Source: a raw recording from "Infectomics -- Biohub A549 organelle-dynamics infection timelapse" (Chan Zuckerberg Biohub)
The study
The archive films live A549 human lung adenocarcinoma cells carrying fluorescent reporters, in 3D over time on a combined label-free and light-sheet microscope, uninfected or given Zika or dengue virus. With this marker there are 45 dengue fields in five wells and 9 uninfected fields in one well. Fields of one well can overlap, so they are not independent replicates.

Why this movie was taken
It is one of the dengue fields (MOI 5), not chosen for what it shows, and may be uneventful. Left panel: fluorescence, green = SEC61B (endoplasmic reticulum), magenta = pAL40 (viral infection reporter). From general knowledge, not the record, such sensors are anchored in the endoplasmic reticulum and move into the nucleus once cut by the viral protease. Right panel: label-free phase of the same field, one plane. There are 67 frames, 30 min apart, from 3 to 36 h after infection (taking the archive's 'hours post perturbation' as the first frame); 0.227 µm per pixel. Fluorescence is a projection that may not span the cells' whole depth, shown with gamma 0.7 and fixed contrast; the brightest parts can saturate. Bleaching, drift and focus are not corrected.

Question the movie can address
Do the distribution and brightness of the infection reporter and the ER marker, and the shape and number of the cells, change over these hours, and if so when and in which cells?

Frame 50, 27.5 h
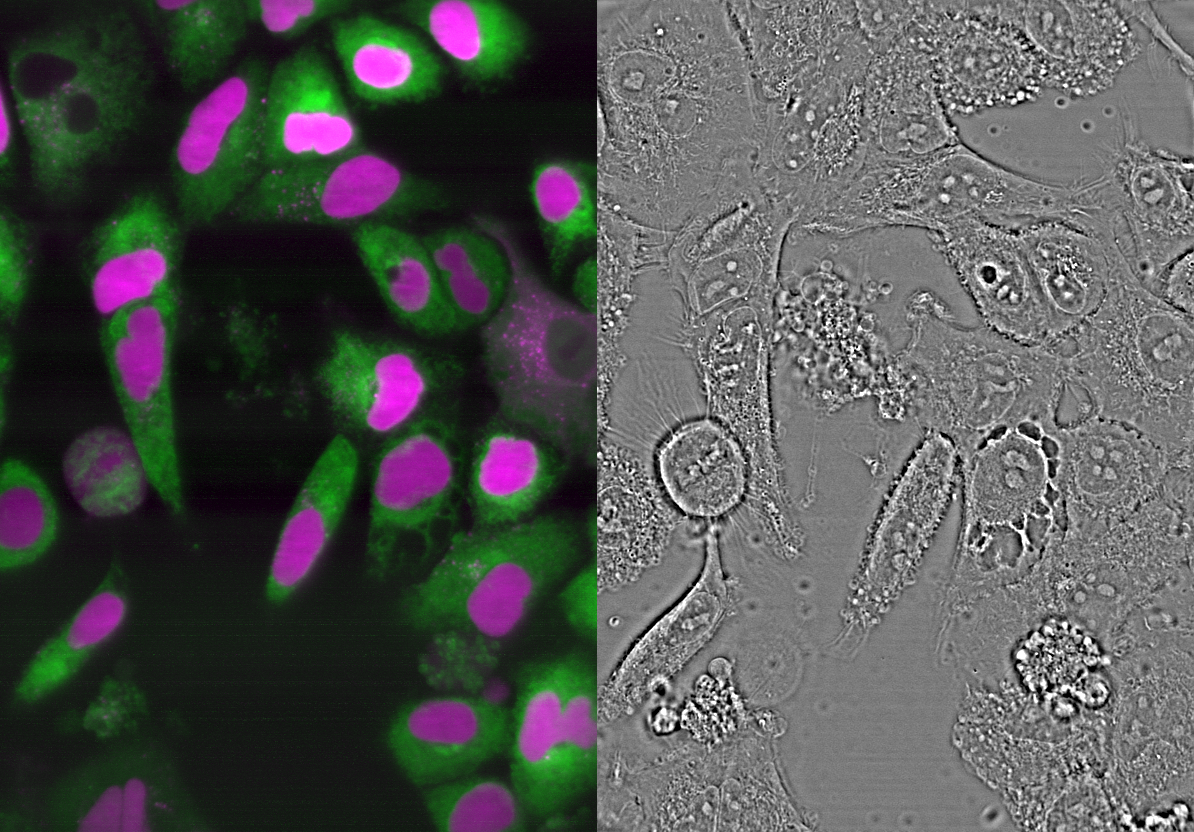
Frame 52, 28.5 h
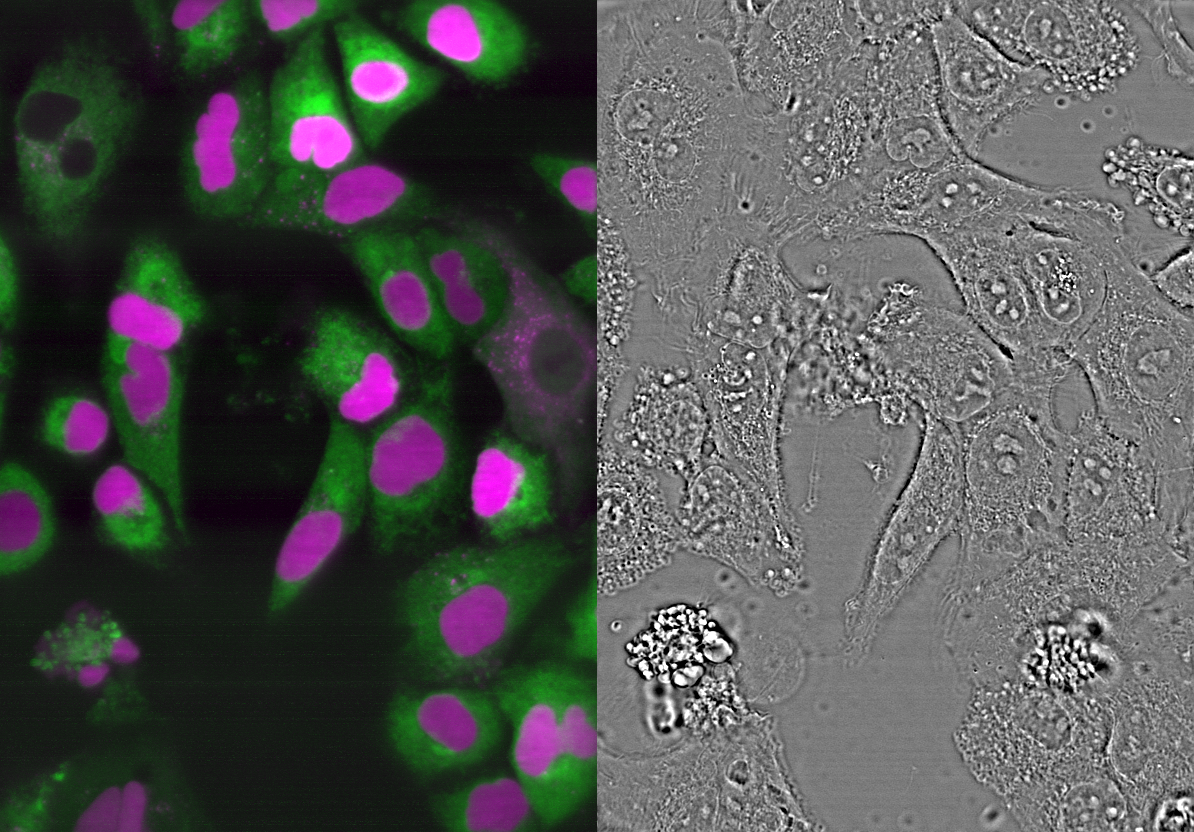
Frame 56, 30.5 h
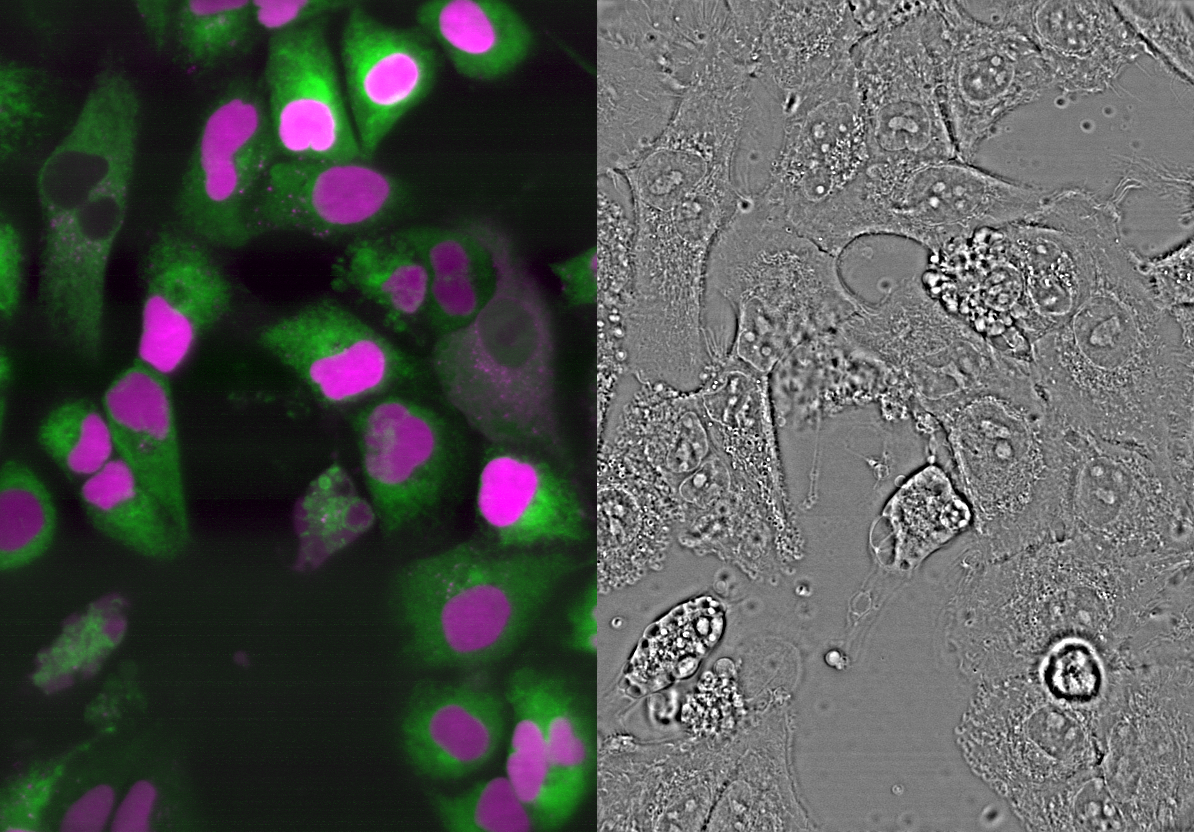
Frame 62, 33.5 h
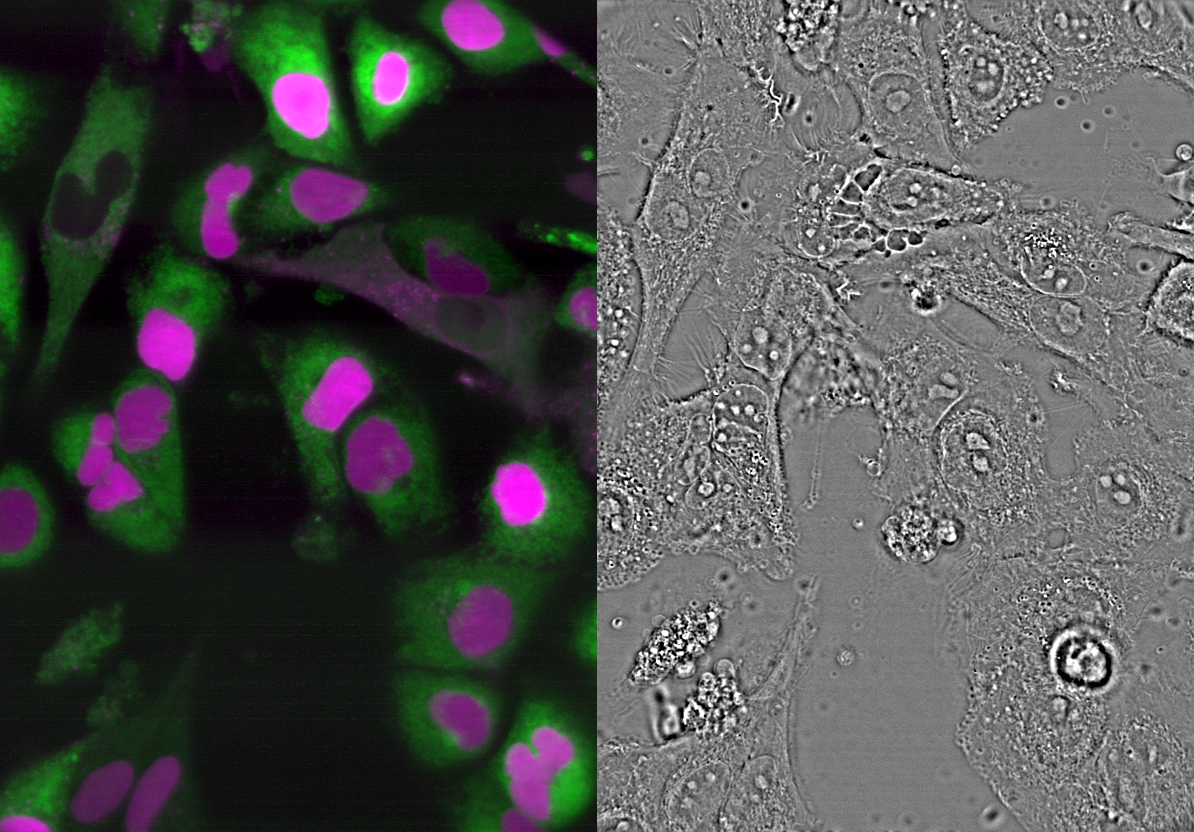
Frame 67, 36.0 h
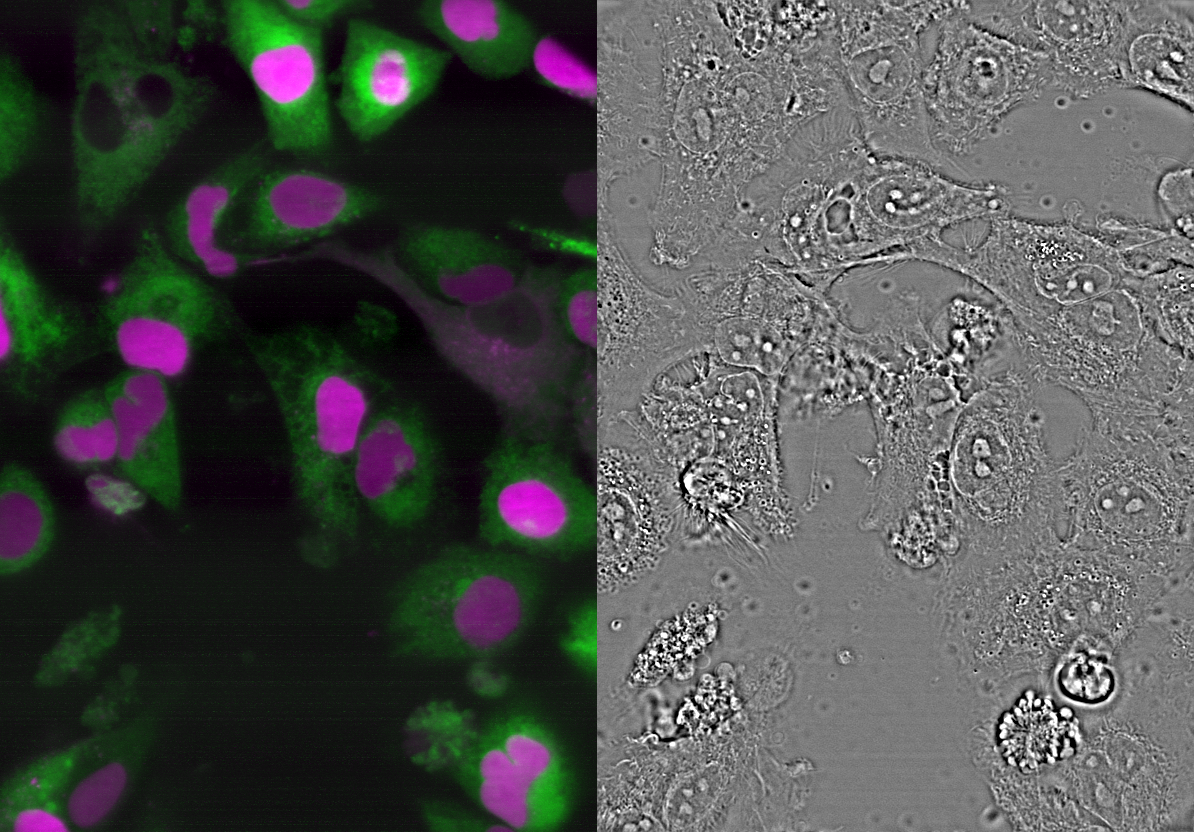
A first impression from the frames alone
Compact ER cap with a dark core beside an indented or displaced nucleus. Seen: from about 28.5 h to the end, SEC61B in the upper left-stack cell concentrates on one side of the nucleus around a persistent dark centre. The reporter-filled nucleus sits flattened at the other side. The upper cell of the central pair has a similar ER-rich cap facing a kidney-shaped nucleus at about 26.5-29 h, with a small dark spot. The notes report no consistent ER remodelling, but a polarised cap in a subset of cells would be missed by average brightness. Established: flaviviruses build perinuclear ER-derived replication compartments, and Zika infection can indent nuclei beside them. Inference: the cap could be such a compartment, or simply ER packed around a centrosome/Golgi zone in a polarised cell.

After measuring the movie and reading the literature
Dengue-infected cells gather ER beside the nucleus
In late dengue fields 55 of 121 scored cell views showed endoplasmic reticulum (ER) piled into a bright patch on one side of the nucleus, against 3 of 63 in uninfected fields, and a few patches had a dark centre; similar structures are already described for Zika and dengue viruses, and no viral marker was available here to say what these are.

What cannot be tested comes first. No viral RNA, viral protein, Golgi or centrosome marker and no 3D stack was available, and all uninfected fields come from one well. With four dengue and two uninfected fields, the field-level comparison cannot go below p=0.067, the value obtained.

The observation itself is real. The upper cell of the left stack carries a one-sided SEC61B cap with a dark centre late in the movie. Its brightest perinuclear sector is 2.0-4.3 times the median, unsaturated, and in frames 58-67 the core has 0.58-0.75 of the brightness of its ring. Two details need correcting: by eye the cap is already there at about 17.5 h, and the late nucleus is flattened rather than indented. A second cell has a similar cap that has mostly gone by frames 63-67.

I scored shuffled, unlabelled crops twice. Caps were present in 55/121 late dengue views and 3/63 late uninfected views; at about 4 h they were in 1/38 and 1/13. All four dengue fields were well above both controls. Some cells recur, and I had seen whole frames before scoring. Automatic asymmetry agrees in direction but is much weaker: it is equal early, higher in dengue from 14 h in the binned data, and falls again by 36 h, with one dengue field barely above a control. Nuclear concavity did not differ, so a link between infection and nuclear indentation is not supported. Among late dengue cells asymmetry did not rise with the reporter's nuclear ratio. Dark cores were seen in 7/121 late dengue views and 0/63 uninfected, too few to test.

Could the projection have made the caps? A thicker region would brighten both channels. In dengue cells with strong green asymmetry, red rose less in the same sector (1.19 against 1.72), though not in all cells, and glare limits this test.

The best inference is the known juxtanuclear concentration of ER in flavivirus infection. PMC8699624 describes, for Zika and in a similar form for dengue serotype 2, an ER toroid beside a bean-shaped nucleus, with the centrosome in the core and Golgi associated. The reader's two alternatives may be one structure. PMC10754076 filmed perinuclear ER concentration with viral proteins and RNA. Stress-related compaction remains possible. The record reports nothing on this. What is left as new is live timing in A549 cells and one cap that appears to dissolve.

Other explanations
1) Ordinary polarised ER packing around centrosome/Golgi, unrelated to virus: 0.1. For: 3/63 late uninfected views have caps, automatic asymmetry >1.5 is found in 48/145 uninfected cells, index cell is crowded. Against: blind excess in all four dengue fields, absence early.
2) Stress or pre-death ER compaction rather than a replication compartment: 0.2. For: many dying cells in the main movie; perinuclear ER remodelling in proteotoxic stress (PMC10505911, abstract only). Against: index cell keeps cap and intact nucleus to 36 h.
3) Projection, thickness or saturation: 0.05 as sole cause. In dengue cells with green sector >1.5, red in that sector rises less (median 1.19 vs green 1.72; n=137), which thickness alone would not give; but 36% of them do show a comparable red rise, and nuclear glare contaminates red. In uninfected cells both channels rise (1.67 vs 1.61, n=48), as expected if the reporter is on ER or the cell is thicker. No cap saturation in the index cell.
4) Dark core is a vacuole or droplet: 0.15. One phase plane shows no bright-rimmed vacuole at the cap.
5) Well effect: cannot be excluded with one uninfected well; wells match at 3-6.5 h in asymmetry.

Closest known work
Nearest: PMC8699624 (opened). Zika in SNB19 cells condenses ER beside a concave 'bean-like' nucleus, mostly as a toroid (60% of infected cells at 24 h), with centrosome in the core and Golgi at core or surface; DENV-2 forms similar toroids, mature at 48 h (caption of its Figure 1g: calnexin and Env). Same: one-sided juxtanuclear ER, hollow core, misshapen nucleus in examples. Differs: astrocytoma, mostly fixed and stained; here live A549, cap by about 17.5 h in one followed cell, dark cores few.
PMC10754076 (opened): live super-resolution of ER concentrating into perinuclear compartments with NS proteins and dsRNA, rising from 16 h; DENV similar. Differs: mostly Zika in HeLa; no dark core in the text I read.
PMC9640912 (opened): cleavable ER reporter in DENV-infected U2OS; nuclear reporter from about 8 h, ER signal increases. No cap scoring in the passages read.
PMC7708840 (abstract only): Zika induces dense central tubular ER matrix.
PMC11915877 (abstract only): JEV NS1 concentrates ER perinuclearly.
Left as new: only live timing in A549 and one cap that seems to dissolve.

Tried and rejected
First automatic track of the index cell followed a different, brighter cell, discarded. Second track valid only for frames 52-67, core finder only 58-67. Nuclear solidity and late radial compactness: no dengue/uninfected difference. Cell-by-cell link with reporter N/C in late dengue: negative (rho -0.19); cells with N/C below 1 had median asymmetry 1.43 (n=24) vs 1.53 (n=463). Dark-core frequency: too few. Field-level test: p=0.067, the floor. Thickness test with the red channel: partly informative. Gaps and unscorable or mitotic crops were excluded before unblinding. 3D stack and stains not available.

